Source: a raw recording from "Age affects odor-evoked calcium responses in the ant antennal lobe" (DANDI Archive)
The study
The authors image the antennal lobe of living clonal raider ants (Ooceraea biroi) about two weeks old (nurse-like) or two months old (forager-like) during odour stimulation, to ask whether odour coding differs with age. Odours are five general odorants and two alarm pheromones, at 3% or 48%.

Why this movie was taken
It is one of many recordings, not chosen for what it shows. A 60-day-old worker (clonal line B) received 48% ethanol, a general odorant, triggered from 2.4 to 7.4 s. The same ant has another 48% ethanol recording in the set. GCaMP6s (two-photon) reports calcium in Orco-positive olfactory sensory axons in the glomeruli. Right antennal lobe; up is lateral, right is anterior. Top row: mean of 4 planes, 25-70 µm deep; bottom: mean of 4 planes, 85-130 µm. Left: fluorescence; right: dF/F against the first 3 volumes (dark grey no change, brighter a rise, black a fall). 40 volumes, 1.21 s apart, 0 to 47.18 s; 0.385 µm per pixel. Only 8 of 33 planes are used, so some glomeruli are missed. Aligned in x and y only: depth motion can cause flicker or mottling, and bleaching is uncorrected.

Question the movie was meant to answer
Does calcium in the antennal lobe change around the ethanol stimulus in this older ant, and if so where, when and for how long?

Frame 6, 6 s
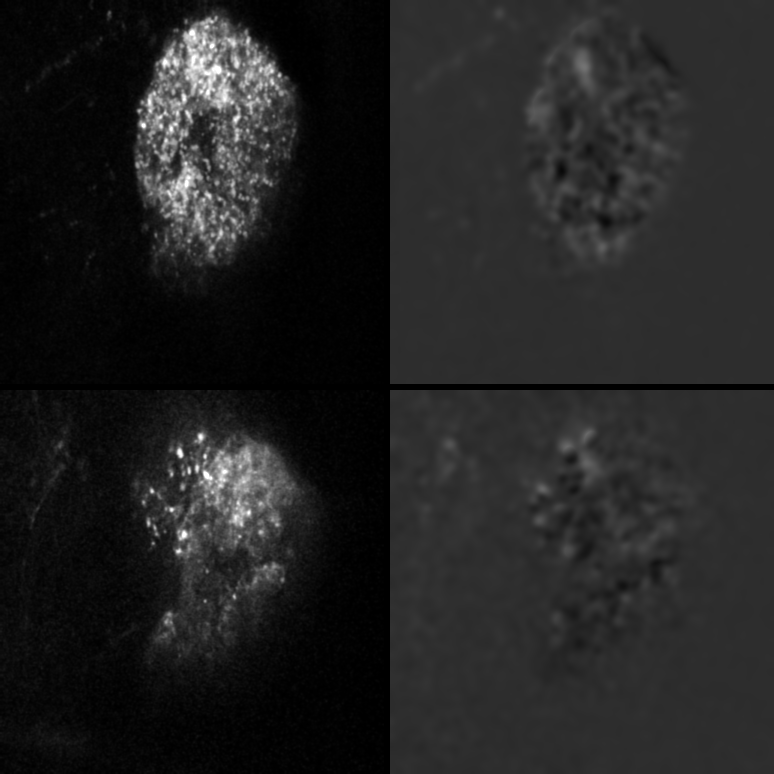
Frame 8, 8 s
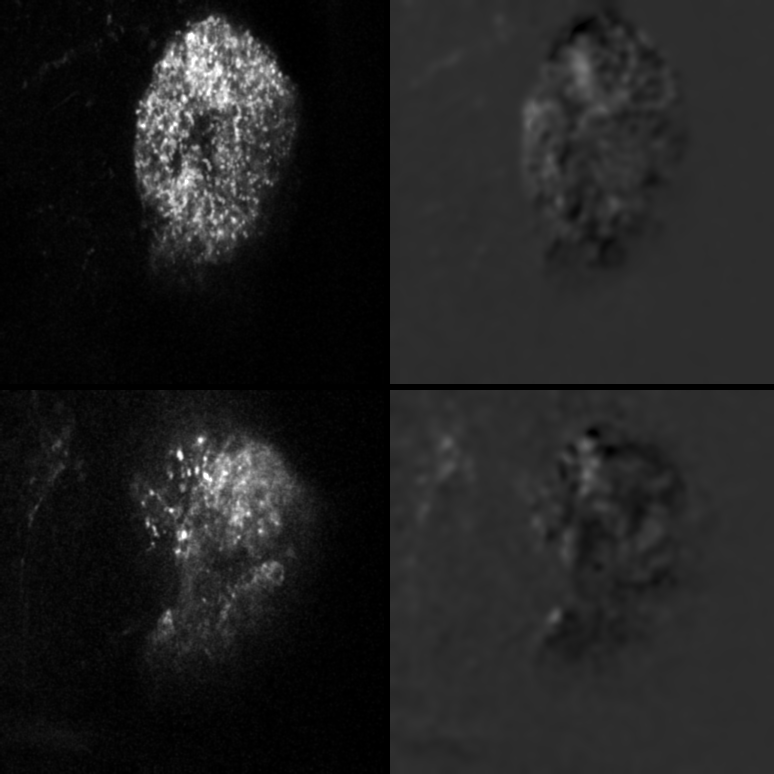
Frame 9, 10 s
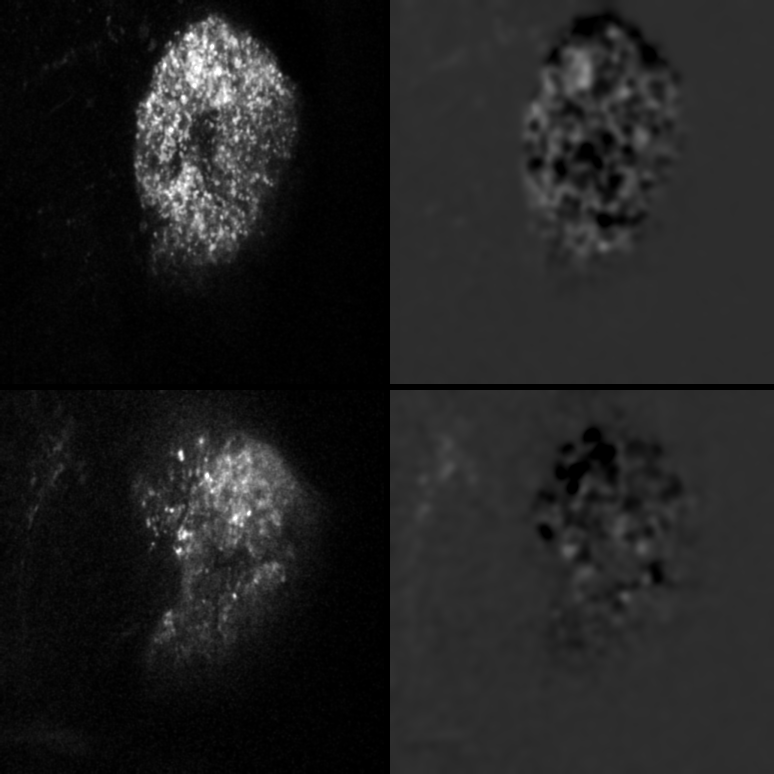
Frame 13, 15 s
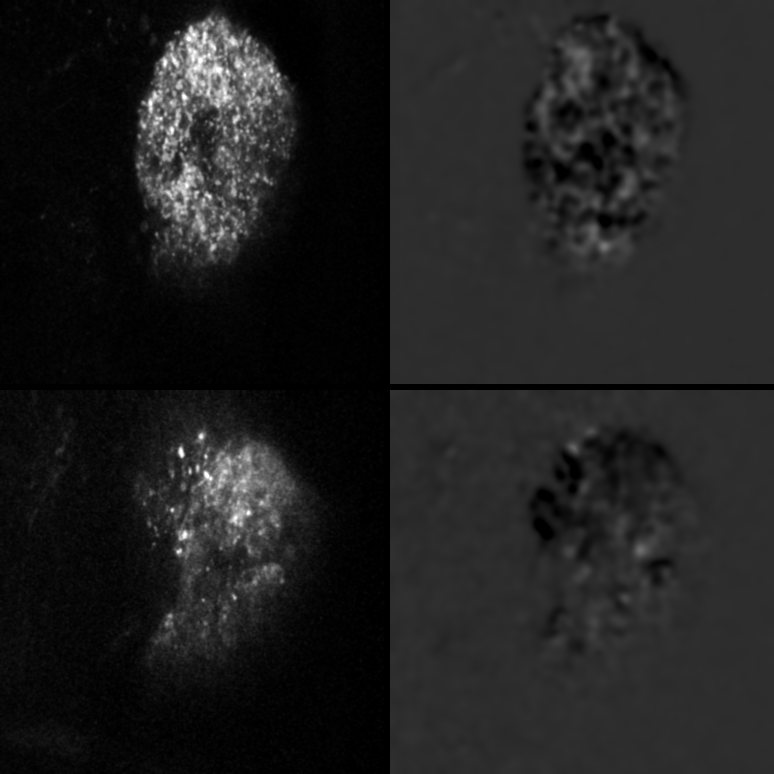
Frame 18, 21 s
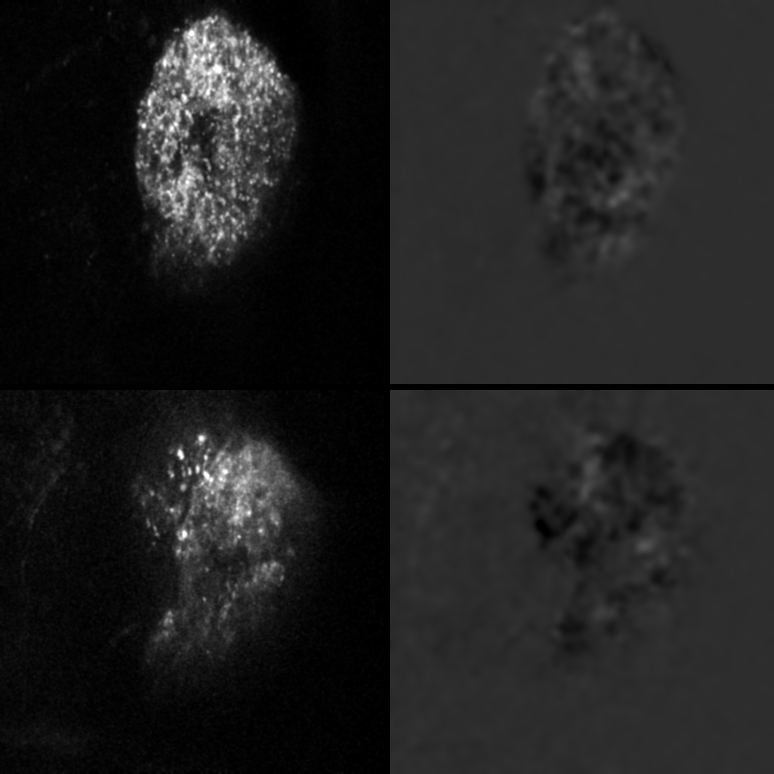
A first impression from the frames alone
A single lateral patch rises during ethanol and outlasts it by about 10 s, beyond what lobe position explains. Seen: the patch appears by about 5 s and is still raised at 7 s, when the rest of the superficial slab is almost flat, with its puncta in their baseline arrangement. At 21 s, again near rest, it has fallen to about half (15% to 7% in the notes), and it is gone at 31 s. When displaced, it is about twice as bright at 10-12 s as at 22-27 s. Inference: calcium in the terminals of one or a few ethanol-sensitive glomeruli rises and clears slowly. Known: GCaMP6s decays slowly, but usually over a few seconds or less, so lingering ethanol, continued firing or release from internal stores may contribute. The notes report a superficial lateral rise to the same odour in another old ant and faintly in a third, which makes a stereotyped ethanol glomerulus plausible.

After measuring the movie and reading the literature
Ethanol brightens one ant-brain spot for several seconds
In an old clonal raider ant, one small lateral spot of smell-nerve endings brightened while ethanol was on and probably faded over several seconds, but the same ant's second ethanol trial showed no fresh rise and brain movement exaggerates how long the spot appears to stay bright.

What is missing comes first. The claim needs a solvent trial, 3D registration and a same-ant repeat. The first two could not be run on these files. The third came out against it: 0 of 1 same-ant ethanol repeats shows a fresh rise. There the aligned patch is already 13-25% above depth-matched late frames before odour and declines. Its mean is about 80% of display range, so clipping may hide a rise; this was not measured.

In the main movie a small lateral patch is flat before odour, rises between 3.6 and 4.8 s, and at 7.3 s stands 17% above the lobe while other puncta are almost in their baseline arrangement. With motion regressed out, 0 of 160 control patches rise as much at 6.0, 7.3 or 8.5 s; with depth-matched frames 2-4 of 164 do. Controls overlap and the patch was chosen by eye, so these are ranks, not p-values. A lateral odour-timed rise is seen in 3 of 4 ethanol movies and 3 of 3 old ants. The same ant's 4-methyl-3-heptanol trial shows none, but another ant given 4-methyl-3-heptanone has a later, longer lateral patch, so lateral position is not ethanol-specific.

The tail is smaller than it looks, and was depth-matched in 1 movie only. From 10 to 30 s the lobe is displaced, and the frame at 29 s reaches a ratio of 1.38, as high as odour frames; even depth-matched it is +14%, though the match is weak. Depth-matched excess is 14% at 9.7 s and 6-9% at 16-17 s, then not separable from zero at 18-21 s. Motion regression is weaker at 10.9 s (20 of 160 controls higher), and ratio maps do not always put the patch above the lobe's 99th percentile. Ant C drifts up again at 34-38 s without odour.

Averaging matters: each panel is a mean of 4 planes 15 µm apart, aligned in x and y only, so depth shifts can brighten a patch. That can produce much of the signal after 10 s; it is unlikely, but not excluded, for 6-8.5 s.

Seen: an odour-timed local rise with a tail of several seconds. Untested: glomerulus identity, ethanol specificity, and why it lingers. The nearest paper opened, on carpenter ants, already describes slow returns over several seconds; flies show prolonged responses in sensory terminals. The source counts ethanol glomeruli. Only one more example remains as new.

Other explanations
1) Depth motion. Contributes to the tail (29 s frame; displaced frames 10-30 s). Does not explain 6-8.5 s by the tests in checks, but a local tilt in depth was not excluded without 3D registration. About 0.12 for the rise, 0.35 for everything after 10 s.
2) Lingering ethanol rather than lingering calcium. Not excluded; no odour-concentration record. About 0.35 as part of the tail. Ants B and C fall to 1.09 and 1.08 by 11-12 s, with later ups and downs.
3) Mechanosensory, solvent or valve response. Not directly tested. The same ant's heptanol trial is negative at the patch, and the paper says each ant was screened with paraffin oil. About 0.08.
4) Bleaching or normalisation. Cannot make the rise; does limit return-to-baseline claims. About 0.03.
5) Spontaneous fluctuation. In the second trial the patch was 13-25% above depth-matched late frames before odour (0 of 141 controls). Shared timing in 3 ants argues against it. About 0.1.

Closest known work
Nearest: PMC2841603 (opened; Camponotus fellah): most glomerular responses to aliphatic odours return slowly over several seconds after a 1 s pulse, some with a prolonged tonic part. Differs: projection neurons, dye. PMC11265976 (opened, source): same line, odour and dose; counts ethanol glomeruli. PMC5960692 (opened; Drosophila): Orco sensory axon terminals show on, off and prolonged GCaMP responses to 10 s odours. Left as new: only one more instance, in sensory terminals of an old raider ant with ethanol. PMC13733831 (short text, no matching words): spontaneous activity in developing ant olfactory system. Abstracts only: PMC4994068, PMC3499765, PMC11449909.

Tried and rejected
First script failed on a missing module. Unmatched dF/F traces rejected for the tail because displaced frames brighten the patch. Motion regression gave weak, mixed results at 10-20 s, so depth-matched frames were used. Cross-trial depth matching gave no common baseline: best matches 0.77-0.86 in frames 1-27, patch/lobe 1.65-1.72 against 2.29. Deep-slab search found nothing above scatter. Spot at y 173 rejected as evoked; it was high before odour and also ranks 0 of 141 in several heptanol frames. Not run: 3D registration and single-plane traces (only 4-plane means supplied), solvent trial, fraction of clipped pixels inside the patch, depth matching in ants B and C.

